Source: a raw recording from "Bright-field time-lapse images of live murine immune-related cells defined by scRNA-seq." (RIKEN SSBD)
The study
Single live mouse cells were filmed in bright field (Nikon Ti2-E, 20x objective), then isolated by an automated cell picker and profiled by single-cell RNA sequencing, which assigned each cell's type. One set covers three cell lines (T cell, leukemia, hematopoietic progenitor), the other primary blood mononuclear cells.

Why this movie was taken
It is one recording of many, collected to pair the live appearance of single cells with a sequencing-defined type; it was not chosen for any event. This cell was typed as the leukemia line; the three lines were apparently imaged as a mixture (inferred from the file name). No treatment, stimulus or control is recorded; medium, temperature and substrate are unknown. Greyscale is transmitted light in one focal plane; brightness is optical contrast and depends on focus, not a reporter. 30 frames, 1 min apart, 0 to 29 min, none dropped or averaged. The field is a 32 x 32 µm crop, enlarged 4x (0.08 µm per pixel as shown), with fixed contrast. The crop appears re-centred on the cell in each frame, so travel cannot be measured and neighbours or debris may shift. Any other cell in view is of unknown type.

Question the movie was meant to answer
The record states no specific one; what do this cell's shape, outline and internal texture look like over 29 min, and do they change?

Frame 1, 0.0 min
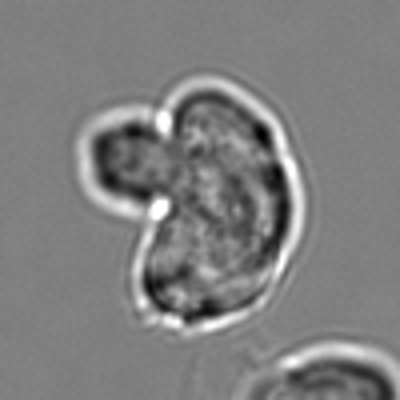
The subject is a single mouse leukemia-line cell, a blood-type cell that usually lives loosely attached or in suspension. Such cells have a large nucleus in a thin layer of cytoplasm, enclosed by a membrane tied to a contractile actin-myosin cortex. In other leukocytes, myosin tension pressurises the cytoplasm. Where the cortex weakens or detaches, the membrane swells out as a bleb; where actin polymerises, it pushes out a broader protrusion. No treatment is recorded, so the recording probably shows spontaneous behaviour: how far this cortex reshapes the cell in half an hour, before sequencing identifies it.

The cell is already far from round. Its kidney-shaped body, about 20 by 13 µm, extends a blunt lobe roughly 7 µm across from its concave side. Grey cytoplasm runs through the neck with no visible boundary, which favours a protrusion of this cell over a second, attached cell, though one frame cannot exclude the latter or a late division. The lobe looks smoother than the body, as if organelles are largely held back. Mottled texture fills the body, probably organelles over a nucleus whose edge I cannot trace. The unbroken outline suggests an intact membrane, and a small ragged tag at one end may be a retracting attachment.

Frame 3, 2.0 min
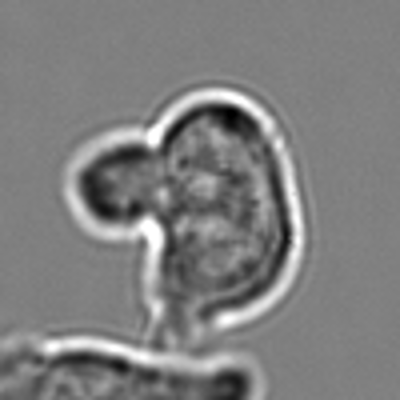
The cell's cortex is remodelling within a minute at the end opposite the lobe's shoulder, where the cell comes into contact with a neighbour. At 1 min this end draws out into a blunt cone whose tip meets the neighbour. By 2 min the body has rounded up again, leaving a pale, thin strand roughly 3 µm long across the gap. Actin and myosin probably shape the taper, while adhesion may hold the tip as the body pulls back. The strand could instead be the neighbour's protrusion, and because the crop is re-centred I cannot tell which cell moved. The ragged tag seen earlier lay near this end, so it may be a habitually adhesive, tail-like region.

The lobe keeps its roughly 7 µm width and broad neck. Blebs in other cells usually retract within a minute or two, so this persistence favours a more stable, actin-supported protrusion, though an attached cell remains possible. The internal mottling rearranges, but focus may contribute.

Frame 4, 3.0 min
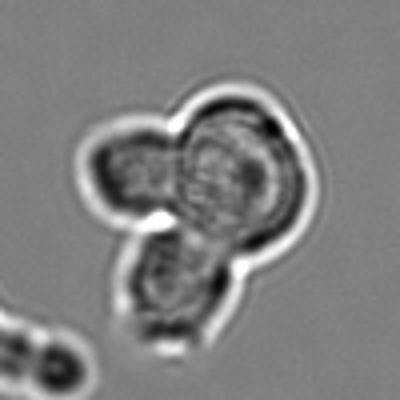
The cell has pinched its body in two within a minute. The kidney shape is now a rounded main compartment, about 11 by 13 µm, joined by a waist roughly 5 µm wide to a second lobe about 8 µm across at the formerly tapered end. Probably local actomyosin contraction narrows the waist and squeezes cytoplasm to either side. This lobe is granular and arises from existing body, so it looks more like a tail-like rear than a fresh bleb. With three unequal parts, cytokinesis seems less likely, though not excluded.

The neighbour is now clearly separate and the strand is gone, so any adhesion was weak or transient. The tail's blunt end remains ragged.

The first lobe persists. A faint dark arc now crosses its base: it could be the edge of a rounded nucleus pressed against the neck, or a boundary with an attached cell, so its continuity with the body is less certain than I first suggested.

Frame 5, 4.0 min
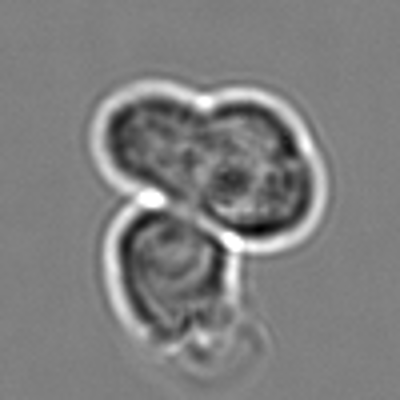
The cell's waist is filling in with a partition rather than tightening. Its two notches stay about 7 µm apart, as they were a minute ago, but a pale line now reaches inward from one notch across about half of the waist, while grey texture still spans the rest. An infolding or ridge of the cortex, probably under actomyosin tension, could do this. A second cell pressed against the first, or a daughter late in division, would also fit, but the compartments are not visibly severed.

The first lobe has opened toward the body. Its base has broadened to about 7 µm, the dark arc is gone, and granular texture now runs into it from the main compartment. Organelles have probably entered, so this lobe now reads more convincingly as part of the same cell.

The lower compartment's far end has spread thin, folded membrane, including a faint rounded flap about 3–4 µm across. This looks like actin-driven ruffling, though thin blebs could look similar, so my earlier reading of a retracting tail is now doubtful: this may be a protruding front.

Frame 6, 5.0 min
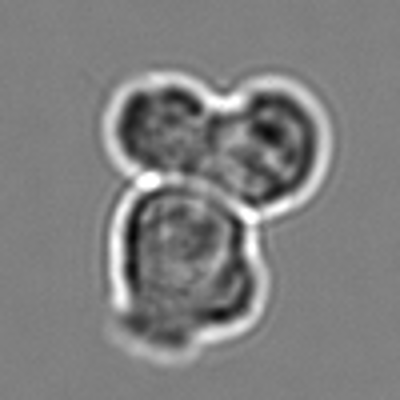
The cell appears to be passing its contents through the waist. Within a minute the upper pair loses roughly an eighth of its projected area while the lower compartment gains at least a third, so cytoplasm has probably flowed toward the end that was spreading folded membrane, although thickening of that margin and tilt may contribute. The waist itself has widened slightly, to about 8–9 µm between its corners, rather than closing.

A pale seam now runs between those corners and bulges into the upper body, and the lower compartment contains its own rounded, granular region about 7 µm across, perhaps a nucleus. Both features would also fit two cells in contact, and a late division remains possible, but separate cells would not be expected to exchange area.

The lower compartment's loose folds have given way to a smooth side bulge and a thin, faint lip at its far end. Cytoplasm has probably filled part of the ruffled margin while another part keeps spreading.

Between the upper lobes, the notch deepens and the bridge narrows from about 7 to 5–6 µm. A dark line partly crosses it again, but texture still spans the rest, so cortical contraction within one cell and two adherent cells both remain possible.

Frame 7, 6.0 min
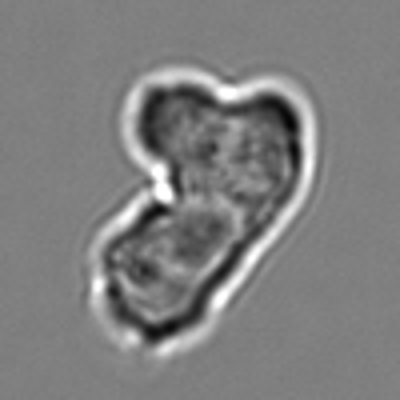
The cell's waist has reopened on one side. One contact corner has smoothed into a continuous flank while the opposite cleft stays deep, and granular texture runs between the upper and lower compartments. The pale seam has become a faint arc capping the lower granular region, perhaps the edge of a nucleus. This fits a single cell whose constriction has relaxed, although two cells flattened together or partly overlapping would also hide a boundary.

The upper pair has relaxed too. Its notch is shallower, the bridge between the lobes has widened from 5–6 to roughly 8 µm, and fine texture crosses it with no dark line. Such rapid widening fits falling local actomyosin tension and cytoplasm flowing back, so two adherent cells here, or late division, look less likely.

The lower compartment has narrowed and straightened, losing its side bulge and most of its thin end lip. Its cortex has probably tightened as the spread margin retracted. Both compartments keep nearly their previous share of the cell's area, so the transfer seen a minute ago has paused rather than reversed.

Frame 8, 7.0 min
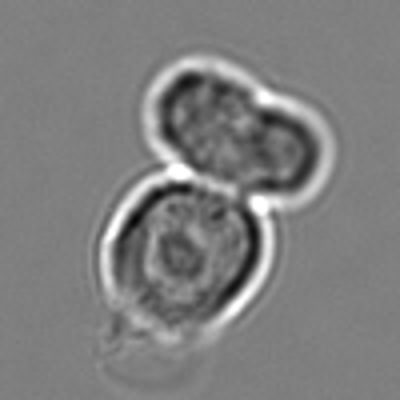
The cell's constriction returns. A cleft has re-formed on the flank that was smooth a minute ago, and a pale seam crosses most of the roughly 7 µm waist. The seam fades near one corner, where dark texture passes between the compartments, so a bridge probably remains. The upper pair's projected area falls by about a sixth while the lower compartment gains a little, as expected if contents keep moving down through that bridge. Two bodies flattening and re-rounding, or sister cells still joined, remain possible, because a pale ridge alone does not prove a cell boundary: similar ridges cross single cells of this line.

The lower compartment has rounded up to about 13 µm across, probably under cortical tension. A dark core about 3 µm wide inside a pale ring may be a nucleolus within its nucleus, though focus could create this. At its free end it has spread a thin, organelle-free veil about 4 µm long with ragged folds, probably an actin-driven ruffle, though a thin bleb could look similar. This revives the protruding-front reading.

The upper pair has become a compact bilobed body, its lobes still broadly continuous.

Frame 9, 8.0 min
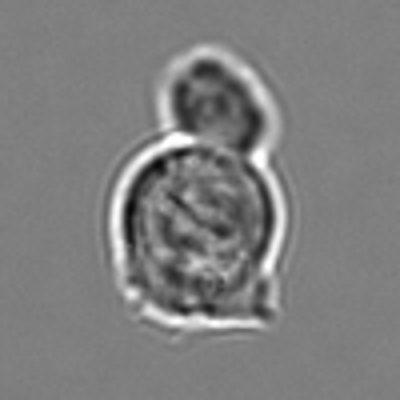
The upper compartment has emptied into the lower one within a minute. The upper body goes from bilobed to one compact lobe, its span falling from about 14 to 8 µm and its projected area halving, while the lower body grows by nearly a third. The combined area drops by less than a tenth. Such reciprocal change fits one cell whose cortex squeezes cytoplasm and organelles through a waist about 7 µm wide into its active end, leaving a small lobe behind. Tilting or sliding of a second cell under the first could shrink the upper body, but would not by itself enlarge the lower one.

The lower body's curved edge continues only faintly across the junction, with no bright seam, so the passage may still be open.

At the lower body's free end, the thin veil is replaced by a thicker, nearly straight margin with angular corners. The veil has probably retracted or filled with cytoplasm, with the corners perhaps held by adhesions.

Its nucleolus-like core is no longer visible, weakening that identification. A dark line about 5–6 µm long might be a nuclear or surface fold; an edge-on chromosome plate seems unlikely after one minute.

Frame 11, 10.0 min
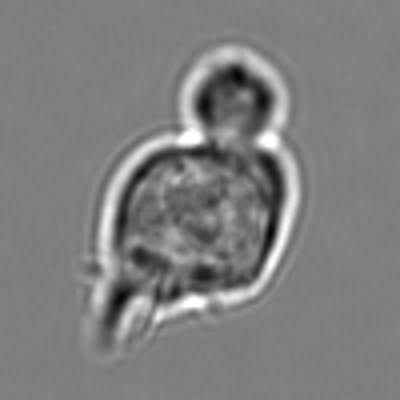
The large lower body is probably gathering its spread margin into a narrow, folded projection. The angular end first converges to a point by 9 min, with dark creases running from the tip deep into the body. By 10 min the margin is oblique, with a tapered finger about 5 µm long at the opposite corner and a looped fold beside it. Cortical contraction against a few adhesions could pull out such a tail, but an actin-driven protrusion is also possible. Its blurred tip suggests it leaves the focal plane. The creases support surface folding as the source of the 8 min line, further weakening a chromosome plate.

The upper body stays compact, 6–7 µm across, with a flat, seam-like base at 9 min, then a rounder outline on a neck about 4–5 µm wide. Grey texture crosses that neck, so a connection is plausible. It is probably what remains of the original lobe after its former partner emptied into the large body, and its size now holds nearly steady, so that transfer seems to be over.

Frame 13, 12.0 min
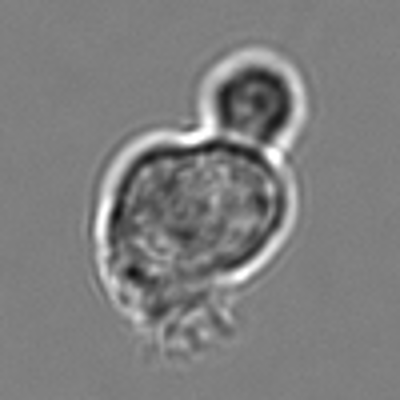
The large cell retracts one protrusion and builds another at the same end, so this region keeps cycling rather than acting as a fixed tail. By 11 min the 5 µm finger is gone and the body has rounded to a nearly perfect disc about 15 µm across, with dark clumps under that margin that may be gathered membrane. A small pointed tag on one flank suggests a brief adhesion under tension, and it too is gone by 12 min. A crumpled, largely organelle-free fringe about 7–8 µm wide then spreads within a minute. Many small folds fit actin-driven ruffling better than a smooth pressure bleb, favouring a protrusive front roughly opposite the small body.

The small body stays about 6 µm across but shifts along the large cell's edge. At 11 min one flank is continuous with the large cell; by 12 min a pale seam and the large cell's dark rim cross nearly the whole base. A separate, loosely adherent small cell or fragment would fit, but so would a persistent lobe whose narrow neck moves in and out of focus.

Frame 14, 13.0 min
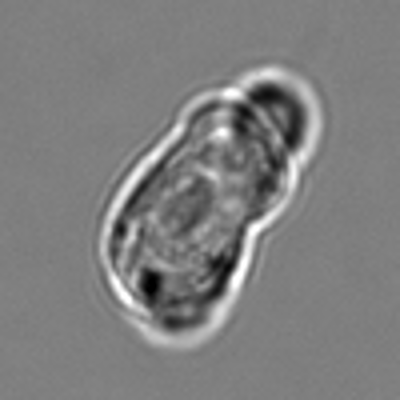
The large cell appears to have shifted its protrusive activity to the other end. Its crumpled fringe has withdrawn into a smooth, blunt margin within a minute, while a broad lobe now swells toward the small body and lengthens the cell to about 20 µm. Contraction at the old fringe probably raised internal pressure and drove cytoplasm into a more compliant cortex. Opposed shoulders mark the lobe's base, and granular texture fills it, so organelles probably moved in. This weakens my 12 min reading of a fixed front opposite the small body.

Dark clumps remain under the withdrawn margin, perhaps folded membrane or vesicles. A smoother oval about 4 µm across has appeared mid-cell, too ambiguous to call a nucleus.

The small body is now a cap behind a nearly straight pale seam, supporting two bodies pressed together or partly overlapping. Overlap could also make some of the apparent lobe, and a narrow hidden connection remains possible.

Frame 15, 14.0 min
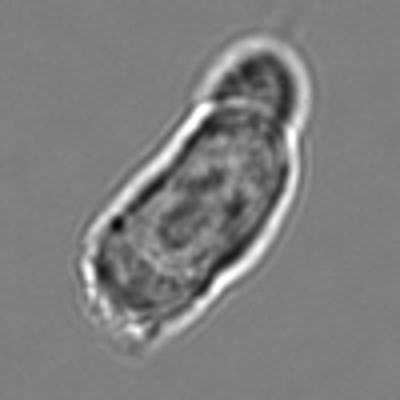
The large cell and the small body have lined up into one tapered column, about 26 µm long instead of 24, as though the pair is polarising along a single axis. One or two very faint, straight strands now run on from the small body's tip along nearly the same line and out of view. They are probably retraction fibres, the membrane tethers that trail from the rear of migrating cells (PMC11473597), which would make the small body the rear; in migrating T cells such a rear is an adhesive uropod (PMC2808253). Tethers pulled from a second, attached cell would look the same.

The large cell's shoulders have flattened into straight flanks, so the lobe seen at 13 min has probably been absorbed as cytoplasm spread evenly beneath a tighter lateral cortex.

The small body has grown into a dome about 8 µm wide and 5–6 µm tall, now granular. Its seam arches into it. Two adherent cells would fit, but so would a broad protrusion of one cell: in other blebbing cells, the old cortex can remain as an arc across the base while organelles move past it.

At the opposite end, the smooth margin has become ragged and beaded, and the darkest clump beneath it has gone. This is probably membrane crumpled by contraction, although renewed ruffling is possible; either way, the quiet there was brief.

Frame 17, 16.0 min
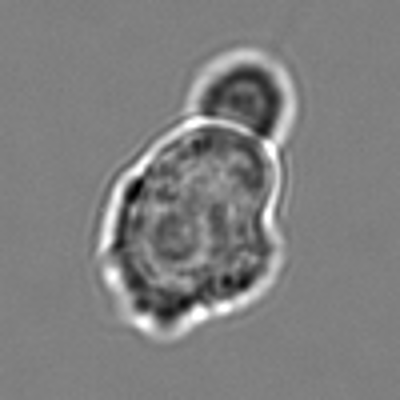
The large cell abandons its column-like posture and rounds up, so the apparent polarisation at 14 min was brief. At 15 min an oblique constriction about 8–9 µm across sets off a granular lobe next to the small body, probably where cortical contraction squeezed cytoplasm forward. By 16 min most of that notch has filled out, and the cell is shorter (about 17–18 µm, down from 21–22) and broader (14 µm), as expected if cortical tension moved forward-squeezed cytoplasm back.

The opposite end spreads a faint veil with a small spike at 15 min, then replaces it with a scalloped margin over dark clumps. Retracted membrane probably gathers there, continuing the protrusion–retraction cycle.

The small body stays attached, and the strand still leaves its tip, clearly at 15 min and more faintly at 16 min, so the rear-like tether outlasts the column. By 16 min the large cell's pale edge runs unbroken across the small body's base. Two adherent bodies would fit, although an overlapping lobe or a connection outside the focal plane remains possible. A rounded structure about 4 µm across again appears in the large cell, perhaps nuclear, but its identity remains uncertain.

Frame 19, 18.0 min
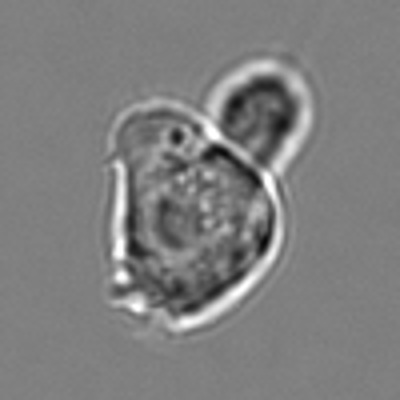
The large cell has now pushed out its most convincing bleb so far. It first rounds up by 17 min, then within a minute a smooth dome about 8 µm wide and 4–5 µm tall swells beside the small body. The dome is pale and poor in organelles, with granular cytoplasm and a dark, roughly 1 µm vesicle-like granule near its base. Probably cortical tension raised the pressure and cytoplasm burst through a weaker patch, although a broad actin-driven lobe is possible.

At 17 min the flank briefly carries a straight spike 4–5 µm long, perhaps a filopodium or edge-on membrane fold. By 18 min it is gone and the flank is taut and straight. The scalloped end has smoothed, leaving a ragged tuft at one corner that is probably gathered membrane.

The small body shifts onto the large cell's shoulder behind a straight seam, which fits a separate adherent body or a lobe seen partly from the side. A faint strand runs from its free end again at 18 min, so the tether persists through the blebbing next to it. The rounded internal structure has persisted since 16 min, so it is probably real, perhaps nuclear.

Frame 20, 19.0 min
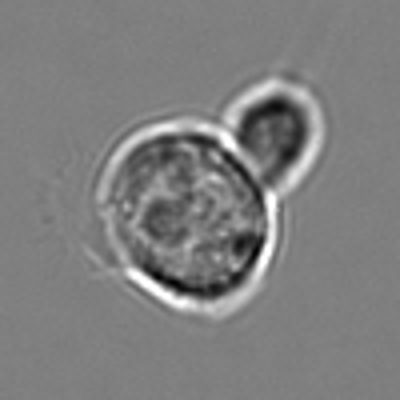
The large cell has absorbed its bleb within a minute and rounded into its most compact shape since the bleb formed, about 13–14 by 16 µm, down from roughly 18 µm long, though less circular than at 11 min. A lifetime under two minutes fits a pressure-driven bleb: in other cells these expand over about 10–30 s and are pulled back over 1–2 min once a new cortex forms beneath the membrane (PMC4632591). Granular cytoplasm now reaches the margin there with no shoulder left, so organelles may also have flowed in as the whole cortex evened out. The dark granule at the bleb's base has moved or left focus.

Rounding is not complete quiescence. On the flank that was taut, the edge is now weak, and a very faint veil with fine strands about 3 µm long extends beyond it. This could be a new thin ruffle, or retraction fibres left as the ragged corner pulled in.

The small body becomes slightly smaller and its free end more pointed, just where the long faint strand leaves it, as if that tether is drawing out the tip. It stays attached behind an unbroken edge. The 4 µm internal structure persists too, still perhaps nuclear.

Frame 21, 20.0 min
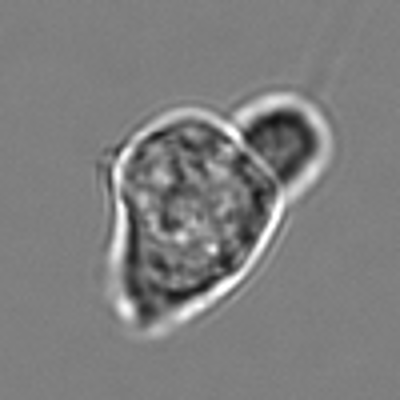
The large cell breaks its rounded symmetry again within a minute, lengthening to about 18 µm and tapering away from the small body to a blunt end 4–5 µm wide. The flank with the weak edge and thin veil is now crisp and slightly concave. The veil therefore probably withdrew rather than filled with cytoplasm, leaving perhaps the small folded tag at the shoulder. Actomyosin tension along both flanks could squeeze cytoplasm into the taper, with adhesion holding its tip. Actin-driven extension is also possible, but straight, converging sides fit a simple pressure bleb poorly.

Organelles move into the base of the taper, and the interior looks coarser, with two bright granules, though a focus shift may contribute. The 4 µm structure is now only a broken dark arc, so its nuclear identity is weaker.

The small body rounds its free end while its base flattens into a thin, straight seam about 5–6 µm long. The strand beyond it is now at its clearest, reaching at least 8 µm, and keeps its direction although the small body has swung round the large cell. It is therefore probably held at its far end, by the substrate or another object, and the large cell's taper points roughly away from it: a rear and a brief leading end.

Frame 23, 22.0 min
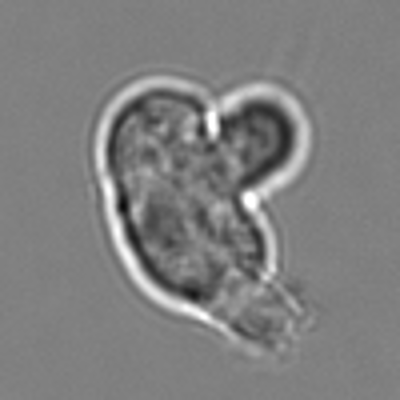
The large cell now looks continuous with the small body. By 21 min the straight seam bows into the small body with granular texture behind it. By 22 min it is gone, and texture spans the roughly 6 µm opening between two sharp clefts. Dispersal of an old cortex across a persistent lobe's base would explain this, but so would overlap or tilting of two cells. The faint strand still leaves the small body in its old direction, as a tethered rear lobe would.

Beside it, a smooth lobe swells at 21 min, then widens and fills with granules. The opposite taper rounds into a broad, blunt end, so contraction has probably redistributed cytoplasm.

The ragged tuft at that end's corner then spreads into a thin, folded veil about 5–6 µm long, edged by a straight spike. This resembles the 12 min fringe: probably renewed actin-driven ruffling, though membrane stretched from an adhesion is possible. The cell can thus build rounded lobes and a thin veil at once.

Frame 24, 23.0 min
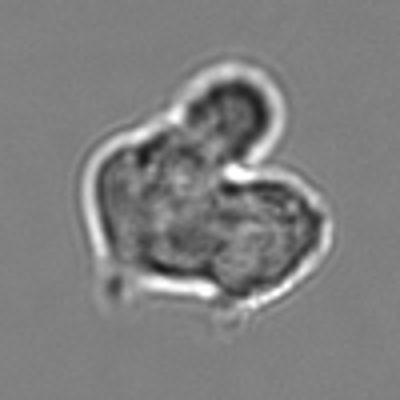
The large cell has probably turned its thin veil into a thick lobe. The veil and its spike are gone. At the same end, if the cell has swung round by roughly 30°, as the small body's shift suggests, a granular lobe about 8 µm wide now has a crisp, bright edge. Cytoplasm and organelles probably flowed in behind the actin-rich front, although the veil could instead have retracted while a separate bleb swelled. A faint tuft beside the lobe may be leftover folded membrane.

The cleft between this lobe and the small body becomes a deep slot, while the opposite cleft opens into a shallow angle over a dark clump. Cortical tension has evidently redistributed, flattening the smooth lobe seen at 22 min into a broad shoulder. The small body's base stays about 6 µm wide, with texture crossing it and no seam, modestly strengthening the one-cell reading, though overlap remains possible.

A faint, blurred appendage about 2–3 µm across appears at the shoulder's far corner, perhaps a small new protrusion or a retraction remnant outside focus.

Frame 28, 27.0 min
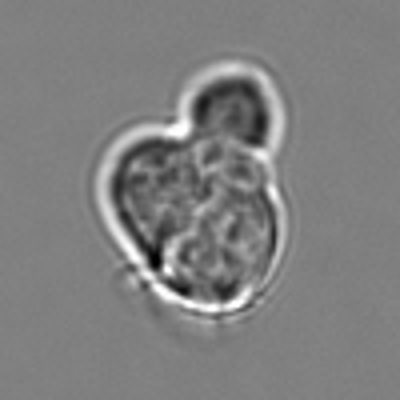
The large cell runs through a full protrusion cycle and ends compact but internally folded. By 24 min a crumpled fringe about 9–10 µm wide flares from a short stalk roughly opposite the small body. A minute later it is gone, leaving a beaded edge and a tapered process reaching about 4 µm sideways; by 26 min that too is only a ragged tuft. Ruffling followed by contraction probably drives this, with a weak adhesion perhaps drawing out the process.

As the tuft gathers, two shoulders swell around the small body, one smooth and bleb-like, widening the cell to about 19 µm. By 27 min they are pulled into a roughly 14 µm body. A pale ridge now crosses it to a dark clump at the margin, probably a deep surface fold or overlapping lobe, though a nuclear edge is possible. A new faint veil lies beyond that margin.

The small body's base pinches to about 4–5 µm at 26 min, then a faint pale arc crosses it. Pinching of a neck or a contact between two bodies would both do this, so the 23 min one-cell reading gains no support here. The strand beyond the small body has faded to near invisibility, so its tether has probably slackened, broken or left focus.

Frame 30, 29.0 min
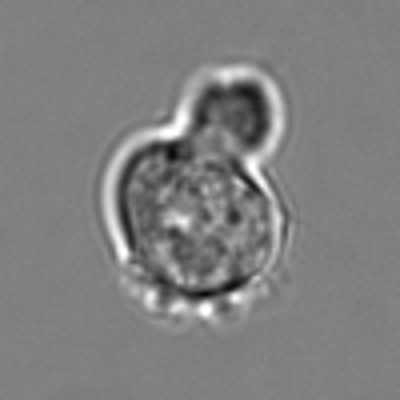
The large cell smooths its folded surface, then pushes out a new fringe, so it ends the recording still remodelling. By 28 min the pale ridge has vanished and the body is a rounded, lopsided mass. Such rapid loss favours a transient fold or overlapping lobe over a nuclear edge. The faint veil has also gone, leaving a beaded flank with a small spike, probably membrane gathered during retraction. By 29 min the body is nearly round, about 13–15 µm across, with a scalloped fringe roughly 12 µm wide and 2–3 µm deep opposite the small body. A dark, smooth body edge behind the beads suggests organelles are held back. Actin-driven ruffling is likely, though clustered small blebs are possible.

The small body gains a shallow dent at its free end. A seam at 28 min becomes a pale wedge at its base, leaving its identity unresolved. Over 29 min, this cell's protrusions turn over within minutes while the small body persists and carries a strand for part of that time, so a rear may have been steadier than any front. Division is not demonstrated.

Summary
This leukemia-line cell keeps remodelling itself without a recorded treatment, probably as actomyosin tension squeezes the cytoplasm and actin extends thin membrane. It starts as a kidney-shaped body with a lobe (0 min). A waist appears at 3 min and stays about 7–8 µm wide, variously crossed by a pale seam (5, 7 min) or open (6 min). From 4 to 8 min the upper compartments lose about two-thirds of their projected area, while the lower one grows by about 70%. The fall in combined area, under a fifth, is much smaller than the upper loss. This is best explained by one cell passing its contents through a constriction, leaving a small body behind that is probably the original lobe; changes of tilt or overlap may contribute.

The large body then rounds up (11 min), elongates to about 20–22 µm (13–15 min), shortens (16–17 min), raises and absorbs a smooth dome within two minutes (18–19 min), then tapers (20 min) and lengthens again (22 min). Thin or crumpled fringes appear at 4, 7, 12, 22, 24 and 29 min, mostly withdrawing or thickening within a minute. The small body stays attached, and from about 14 to 22 min a faint straight strand trails from it in a constant direction. The outline stays intact, suggesting a preserved membrane. Division and net migration are not demonstrated.

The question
Largely answered for shape. The outline clearly changes: lobed at 0 min, waisted at 3–7 min, nearly circular at 11 min, elongated at 13–15 min, domed at 18 min, and rounded with a beaded fringe at 29 min. Its edge alternates between smooth and ruffled. Its texture stays mottled and granular, but the granules and dark clumps rearrange; a single focal plane cannot separate organelle movement from focus or tilt. A rounded structure about 4 µm across recurs at 13–19 min, but the nucleus is never securely identified. Whether the small body belongs to this cell is not settled, so its true outline is uncertain. Other leukemia-line cells in the set also pinch, bulge and ruffle within minutes, although they carry no comparable persistent small body.

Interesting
1. The small body may be a persistent protrusion, or a second cell or fragment. A seam separates it at 13 and 19 min, but texture crosses its base at 22–23 min, and pale ridges also cross single cells of this line, so a seam is weak evidence. The transfer of area at 4–8 min favours a lobe left behind. If it is a cell, the picked sample could be a doublet. Membrane and nuclear dyes in 3D, photoactivated cytoplasmic dye and doublet scoring would test this.

2. The small body could be a uropod-like rear. The strand resembles retraction fibres, the tethers that trail from the rear of migrating cells (PMC11473597), and holds its direction while the small body swings round. Fringes form roughly opposite at 12, 24 and 29 min, but well to one side at 22 min. In migrating T cells, a uropod is rich in CD44 linked to ERM proteins (PMC2808253). The strand is moderately clear, but polarity is speculative. Uncropped tracking with F-actin and CD44 or phospho-ERM labelling would test it.

3. Two protrusion types may share one cortex: a smooth dome (18 min) and folded veils (12, 22 min). I am fairly confident of the shapes, less of the mechanisms. Faster actin and membrane imaging would help. Myosin inhibition should suppress blebs, and Arp2/3 inhibition should suppress veils, perhaps with more blebs, as partial Arp2/3 loss does in T cells (PMC7028084).

